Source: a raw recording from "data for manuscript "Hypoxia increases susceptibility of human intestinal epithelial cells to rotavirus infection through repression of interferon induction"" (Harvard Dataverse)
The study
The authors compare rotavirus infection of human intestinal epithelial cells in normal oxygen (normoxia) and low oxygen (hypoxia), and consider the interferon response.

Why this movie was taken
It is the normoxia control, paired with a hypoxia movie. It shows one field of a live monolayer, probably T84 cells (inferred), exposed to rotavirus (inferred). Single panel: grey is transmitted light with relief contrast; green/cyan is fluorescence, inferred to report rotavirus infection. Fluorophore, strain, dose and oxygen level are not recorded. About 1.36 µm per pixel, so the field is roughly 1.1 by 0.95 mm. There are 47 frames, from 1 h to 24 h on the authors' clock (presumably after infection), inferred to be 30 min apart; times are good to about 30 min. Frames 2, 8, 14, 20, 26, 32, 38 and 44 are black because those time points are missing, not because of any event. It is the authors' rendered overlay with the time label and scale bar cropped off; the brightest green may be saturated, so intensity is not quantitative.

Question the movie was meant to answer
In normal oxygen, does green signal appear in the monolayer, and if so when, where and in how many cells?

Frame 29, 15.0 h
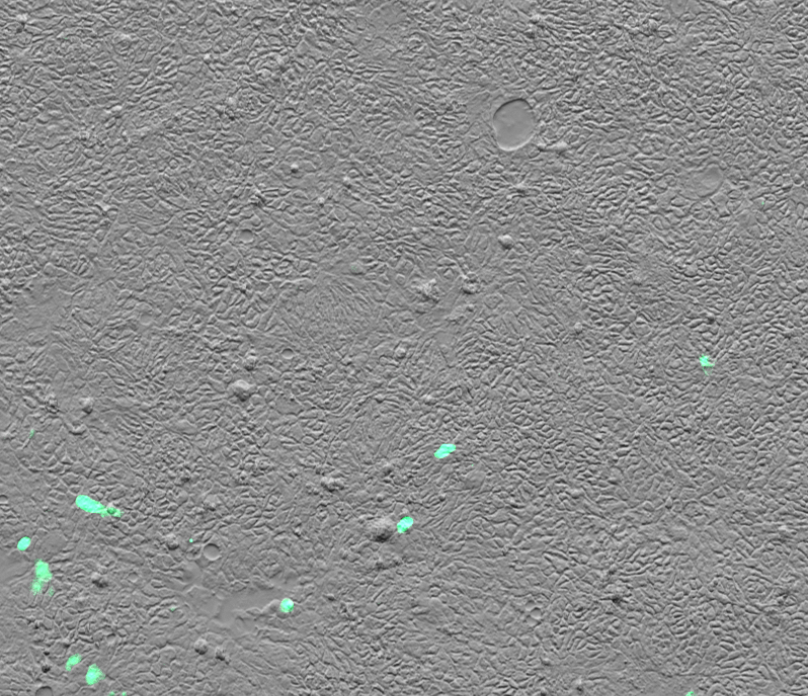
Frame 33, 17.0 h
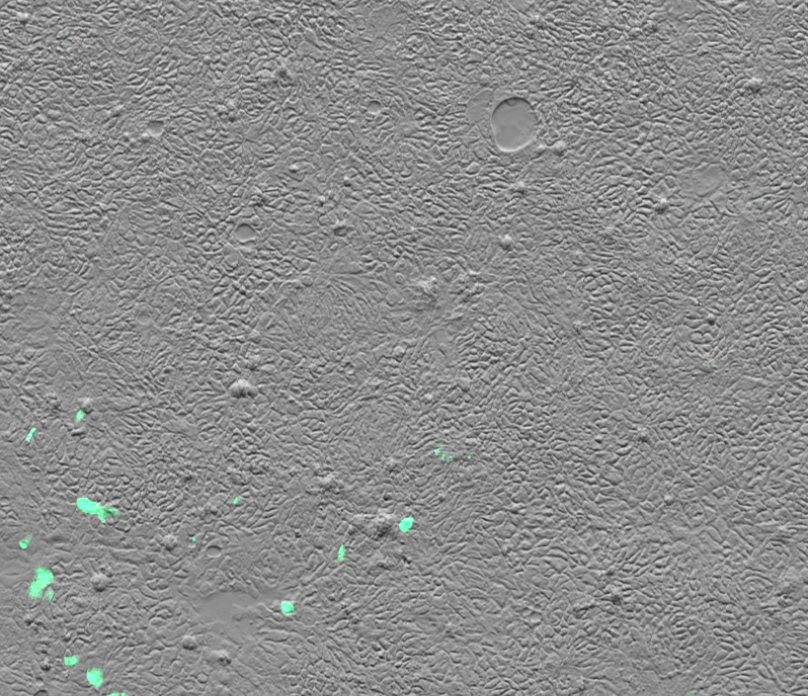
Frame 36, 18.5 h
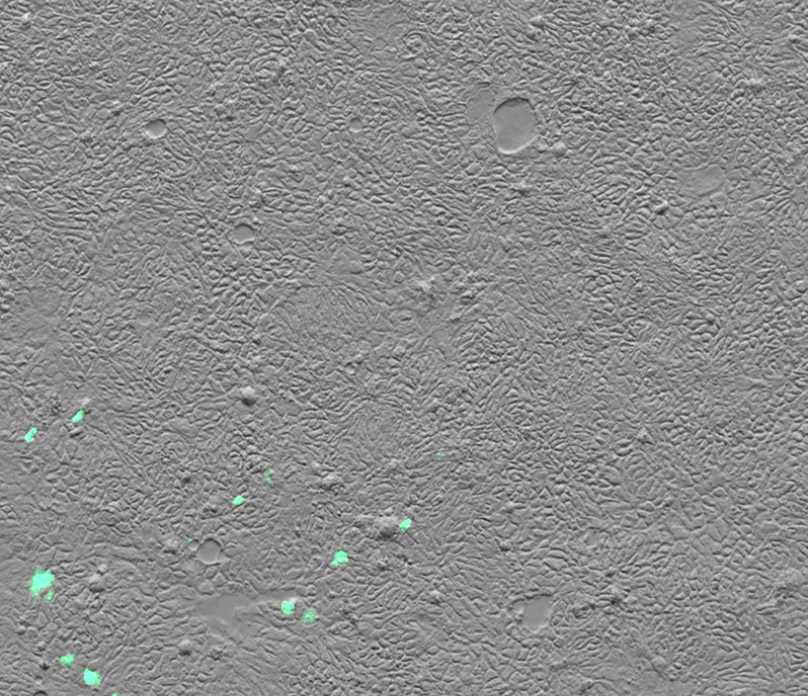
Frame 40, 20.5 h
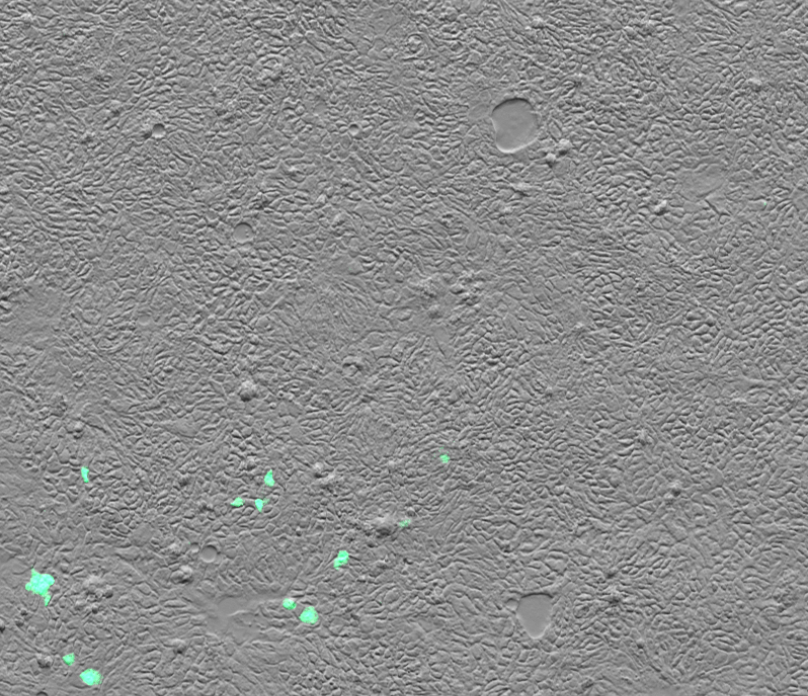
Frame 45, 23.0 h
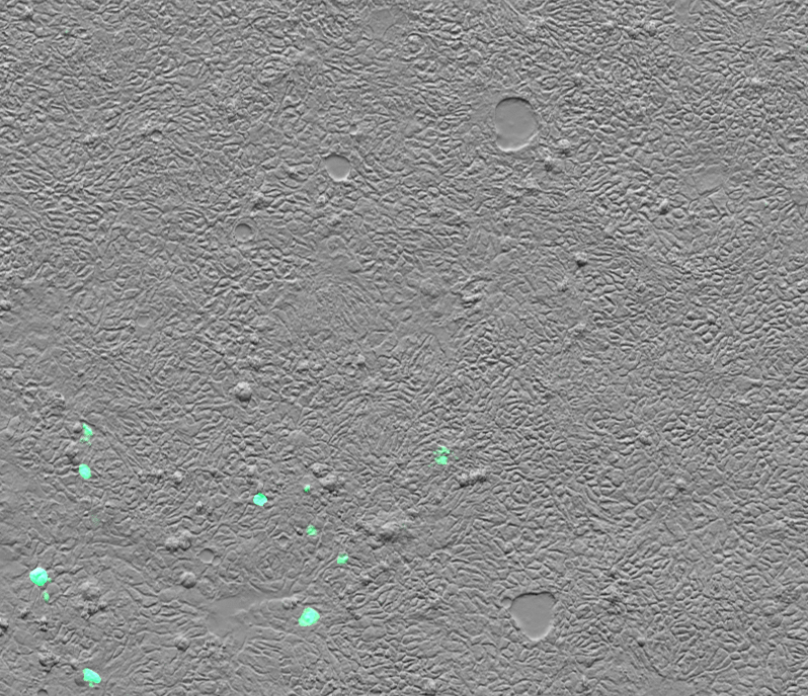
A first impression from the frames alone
Vacated infected sites light up again within hours. Frames show at least four places where a fluorescent cell is lost and a new positive appears in almost the same spot, roughly within 25 µm. These are the wedge cell (lost by 15 h, new signal 18.5 h), the pair (fragmented by 17 h, compact signal about 20 h), a cell beside a rounded body (lost by 20 h, new 22 h), and the tapered cell (lost by 18 h, new 23-24 h). Rings of new positives do not form around lost cells. Inference: the neighbour that closes over or engulfs the dying cell may be the one infected, a corpse-to-closer route that would give one successor rather than a focus. Alternatives are a surviving basal remnant re-expressing, re-drawn debris, or local susceptibility.

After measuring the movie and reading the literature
Infection reappears where infected gut cells died
In one film of rotavirus-infected gut cells, 4 of 8 places where a glowing cell suddenly vanished glowed again at or beside the same spot about 2.5 to 6 hours after it was last seen, which fits the known passing of virus from a dying cell to its neighbours.

Against the claim first: half of the cleanly lost sites never relight, several tests for a special pull of vacated sites are not significant, and the decisive experiments (tracking the closing cell, neutralising virus in the medium) cannot be run on these images.

In normoxia infected cells go out abruptly, and some of the places they leave light again. Of 8 clean abrupt losses picked by rule, 3 relit inside the old footprint and a fourth about 16 um from it, across a rounded body, so it is apparently a different cell. Three of the reader's four places are real, with 1-5 h of true darkness. The pair is not: its fragments stay green throughout. The large tapering cell is an added case.

Is this more than positives clustering? The sharpest test moved each footprint 30-80 um and asked the same question: 0.50 relights expected, 3 seen, p = 0.007; widening the footprint gives p = 0.07. Clustered placement at 25-40 um (p = 0.11-0.46), births near live positives (7 and 7 within 25 um, p = 0.33) and shuffled lifetimes (p = 0.10) do not show an excess. A local excess is suggested, not established.

In hypoxia only 1 of 5 independent places relit by rule, as more than one cell. One more case, read by eye, is striking: a round positive cell disappears between 16.0 and 17.0 h, and about five cells around its remnant light between 18.0 and 20.0 h, although an adjoining tail was already green. So one successor is not a rule.

The simplest account is that virus left by a dying cell infects cells touching the site. Loss, gap and relighting are seen; death, release and infection are inferred. The nearest opened paper describes just this in MA104 cells: adjacent cells light 2-4 h after death, extracellular trypsin is needed, and high local dose explains the speed. Most lags here agree; the tapered cell's, about 5.5 h, is longer. In T84 cells type III interferon limits the second round, which could explain the sparse successors in normoxia; with one field per condition that is inference.

The movies are contrast-scaled overlays of single fields, so a faint or out-of-focus cell could look lost; this could fake a gap, but not readily a new cell elsewhere. The source paper could not be found. What is left as new is small: the known sequence in a probably T84 monolayer, in 4 of 8 losses. The engulfment reading is unsupported.

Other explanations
1. Corpse-to-closer or engulfment route with one successor: about 5% as a distinct mechanism. For: 3 of 8 relights fall inside the old footprint, where a closing cell would lie. Against: no engulfment seen; 1 hypoxia loss gives about five successors; published spread in MA104 needs extracellular trypsin. Closers and contact neighbours cannot be told apart here.
2. Regional clustering only: about 12%. For: clustered nulls p = 0.11-0.46, live-site rate p = 0.33, lifetime shuffle p = 0.10. Against: footprint-matched local test p = 0.007, n = 8 and post hoc.
3. Same cell dimming and recovering, or a remnant: leading reading for the pair; about 5% for the other four (dark 1-5 h). A level hidden by the display cut-off cannot be excluded.
4. Debris, focus change or drift: about 3%. Drift at most about 4 px; new signals grow over hours.
5. Inoculum-infected cells that are slow to show, or infection from a nearby live positive: possible for any single event; about as many births occur near live positives within 25 um (7 and 7). In the rosette an adjoining tail was already green before the loss.

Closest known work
PMC11854656 (opened), nearest: rotavirus SA11-UnaG in MA104 cells, imaged every 30 min. The infected cell dies, directly adjacent cells light 2-4 h later, faster than the about 8 h first round, attributed to high local dose; needs extracellular trypsin. Same: death, dark gap, fast infection of contact neighbours, similar lag. Differs: monkey kidney line, colonies, no oxygen comparison. Left as new: only that the same sequence is seen in a probably T84 monolayer, often with one successor in normoxia.
PMC9472630 (opened): UnaG rotavirus in T84 cells, hourly imaging; type III interferon limits the second round. Same: probable cell type, reporter style. Differs: the passages read count infected cells and do not trace vacated sites.
PMC10790754 (not opened; abstract): calcium waves prime uninfected cells for rapid rotavirus spread. Differs: priming, not vacated sites.
PMC10837083 (not opened; abstract): neighbouring enterocytes engulf Salmonella-infected enterocytes. Differs: bacterium; no relay of infection stated.

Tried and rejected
- Drift or repeated frames as cause: rejected.
- Subthreshold persistence: rejected for four sites at the level the overlay shows, accepted for the pair.
- First track list counted a splitting cluster at (40,575) as a loss with relighting and dropped the tapered-cell relight as too short; corrected in a check.
- Nulls that did not reach 0.05: clustered placement at 25-40 um, live-site rate at 15-50 um, lifetime shuffle, widened footprint. Nulls that did: uniform, clustered at 60 um, 10 um rate, exact footprint. No correction for the number tried.
- A check's rule misses real cases: the site by the rounded body (just outside the widened footprint) and the hypoxia rosette (merged with a neighbouring positive), both read by eye.
- 'One successor' as a general rule: rejected.
- Projection, averaging or excerpting: this is a contrast-scaled overlay of one field, so faint green may be cut off and a cell leaving the focal plane would look lost; that could fake a dark gap in one cell, but not readily a new cell in a new position. Missing time points blur lags by 30-60 min.

